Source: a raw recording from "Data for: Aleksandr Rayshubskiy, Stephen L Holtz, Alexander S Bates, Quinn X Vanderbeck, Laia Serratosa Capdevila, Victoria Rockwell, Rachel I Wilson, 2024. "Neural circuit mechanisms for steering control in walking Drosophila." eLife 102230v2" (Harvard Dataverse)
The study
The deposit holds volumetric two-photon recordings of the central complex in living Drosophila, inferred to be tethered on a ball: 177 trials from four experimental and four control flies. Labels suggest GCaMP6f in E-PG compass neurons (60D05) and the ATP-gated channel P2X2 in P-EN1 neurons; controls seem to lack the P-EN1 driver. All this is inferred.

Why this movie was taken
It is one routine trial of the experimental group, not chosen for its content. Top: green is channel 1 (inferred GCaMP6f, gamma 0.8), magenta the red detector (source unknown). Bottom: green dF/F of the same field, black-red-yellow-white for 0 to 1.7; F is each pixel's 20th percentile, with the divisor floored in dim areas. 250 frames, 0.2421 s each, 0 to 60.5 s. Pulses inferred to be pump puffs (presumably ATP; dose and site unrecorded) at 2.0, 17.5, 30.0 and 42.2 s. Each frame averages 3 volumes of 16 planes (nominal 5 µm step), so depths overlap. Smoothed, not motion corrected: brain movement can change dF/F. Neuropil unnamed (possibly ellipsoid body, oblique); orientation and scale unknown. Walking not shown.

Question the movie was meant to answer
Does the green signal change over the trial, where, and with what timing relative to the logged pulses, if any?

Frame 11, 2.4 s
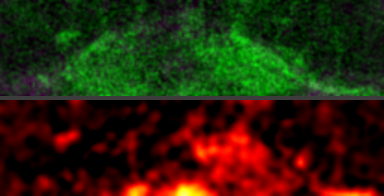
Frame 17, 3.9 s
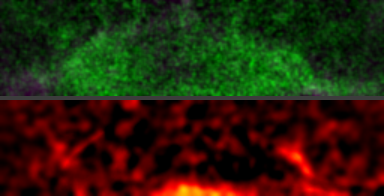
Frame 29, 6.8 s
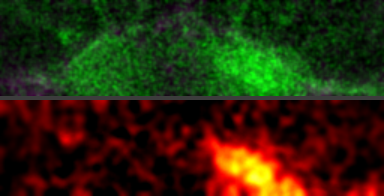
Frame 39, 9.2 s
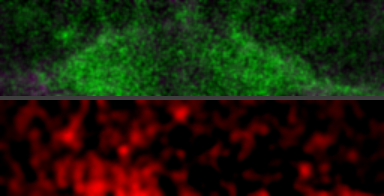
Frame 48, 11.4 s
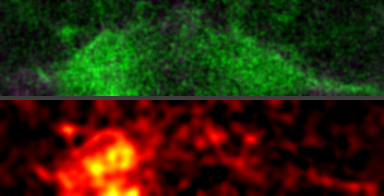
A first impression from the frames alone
A short outer segment of the process-side lobe switches on with the post-pulse focus while the lobe interior between them stays silent. The frames show a bright curved segment at the outer shoulder at 19.0, 31.1, 43.0 and 43.7 s, faint at 3.9 and 44.7 s, whenever the midline focus is strong or waning. The interior is near baseline. Raw GCaMP also shows a rounder shoulder here, most clearly at 43.0-43.7 s, than the straighter flank seen during bumps such as 28.7 s. A single contiguous bump should not light two separated places. Inference: the segment may be neurites or terminals of the same driven E-PG cells, a second activity site, or a local bulge or depth change from the puff that a whole-outline shift measure would miss. The last option would weaken the claim that movement cannot explain the response.

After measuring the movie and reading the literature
Compass cells' side fibre lights after each puff
After all 4 puffs in this recording a thin fibre beside the fly's compass structure brightened, just after the compass activity jumped to a new place; the brightening is not explained by sideways brain movement and is most simply, though not provably here, the output branches of the newly activated compass cells.

A fly keeps track of its heading with a patch of calcium activity, the bump, that moves round the E-PG compass neurons in the ellipsoid body. Here ATP was puffed to drive P-EN1 neurons and make the bump jump. Two tests that would settle the matter cannot be run on these files: separating the 16 averaged planes, and tracing the bright strand to the focus cells.

The segment is real. It brightens after 4 of 4 pulses while the lobe interior goes dark. Movement was a fair worry: the tissue shifts by up to 8 pixels, and pulse 1 falls in such a shift. But a faint strand is present at rest and brightens without its peak moving. Uncorrected green nearly doubles in still frames at pulses 2 to 4, and larger unpulsed movements do not produce it. Against this, block matching at the shoulder reports 2-4 pixels sideways, which the brightening itself can create. Averaging over depth could hide an axial shift, and it makes the strand and the lobe appear side by side when they may lie at different depths.

At its brightest the segment is a compact body with a tail to the base of the lateral process. It rises about one frame after the focus in 4 of 4 pulses. In one other fly, 12 of 12 pulses in three trials light a similar shoulder spot, again later than the focus. That fly does not repeat everything: the gap between spot and focus is not silent, and a left branch rises weakly too. The driverless control (7 pulses, one movie) and the unpuffed trial of fly 23 show no event of this size.

The simplest reading is that these are output branches of the newly driven compass cells. E-PG cells project to the gall, and P-EN stimulation raises E-PG calcium there (PMC5440168), so one bump can light two places. Unpuffed focus activity in fly 17 also raises the spot (0.46 against 0.16 at rest, 5 frames), so a puff is not required, although neighbouring tissue rises as well. In fly 23 the unpulsed coupling is weak, and at matched focus level the strand is brighter after puffs (0.29 against 0.14). Slow decay may explain this, but a separate group of cells recruited in parallel remains possible.

What was seen is the brightening, its place, and its delay, in two flies. The cell identity, the target and the cause are inferred. What is left as new beyond the 2017 work is co-imaging with a bump jump in vivo. For practice, ring regions drawn on a depth average should leave this strand out.

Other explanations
1. Separate 60D05 cells or a branch recruited in parallel by the puff: about 18%. For: weak unpulsed coupling in fly 23, segment about twice as high after puffs at matched focus level, consistent delay. Against: segment/focus ratio is steady over four pulses (0.54-0.59); fly 17 spot rises with unpulsed focus activity (5 frames).
2. Local bulge, lateral or axial shift: about 7%. For: shoulder block matching +2 to +4 px in x, outer threshold edge 2-4 px further out, and no axial test possible. Against: strand peak fixed, raw rise in still frames at 3 of 4 pulses, larger unpulsed movements do not light it, driverless puffed control flat (different, dimmer fly).
3. Scattered light from the focus: about 3%; a thin crescent beyond a strip that falls does not fit in fly 23. In fly 17, where the gap is not dark, spill from the lobe cannot be excluded for part of the spot.
4. Red dye or label bleed-through: about 2%; red in the segment goes 0.067 to 0.078 only.

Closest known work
Nearest: PMC5440168 (Turner-Evans 2017; opened, passages): E-PG cells project to ellipsoid body, bridge and gall; P-EN stimulation with CsChrimson raised E-PG calcium imaged in the gall (Fig 7C caption). Same: P-EN drive reaching E-PG branches outside the ring. Differs: ex vivo, optogenetic, ring and branch not compared in the same frames. Left as new: only the in vivo co-imaging with an evoked bump jump and a branch delay of about one frame.
PMC12279373 (source; opened, passages): same preparation and jump, ring sectors only.
PMC9477501 (Hulse 2021; opened around 'gall'): anatomy and connectivity in the gall.
PMC6150698 (Franconville 2018; not opened, abstract only).

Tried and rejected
Outward movement of a bright rim: unlikely. Red bleed-through: unlikely. Symmetric outline artefact (mirror ROI): rejected in fly 23. The rule that one bump cannot light two separated places: rejected, since compass cells have branches outside the ring. Spontaneous segment-focus coupling in fly 23: r 0.53 with a 4 s exclusion became 0.15 with 7 s and still frames, so not claimed. Saturation as the cause of the lag: rejected, the lag persists at 20% rise and against unsaturated focus rim in fly 17. Strict one-sidedness across flies: dropped.

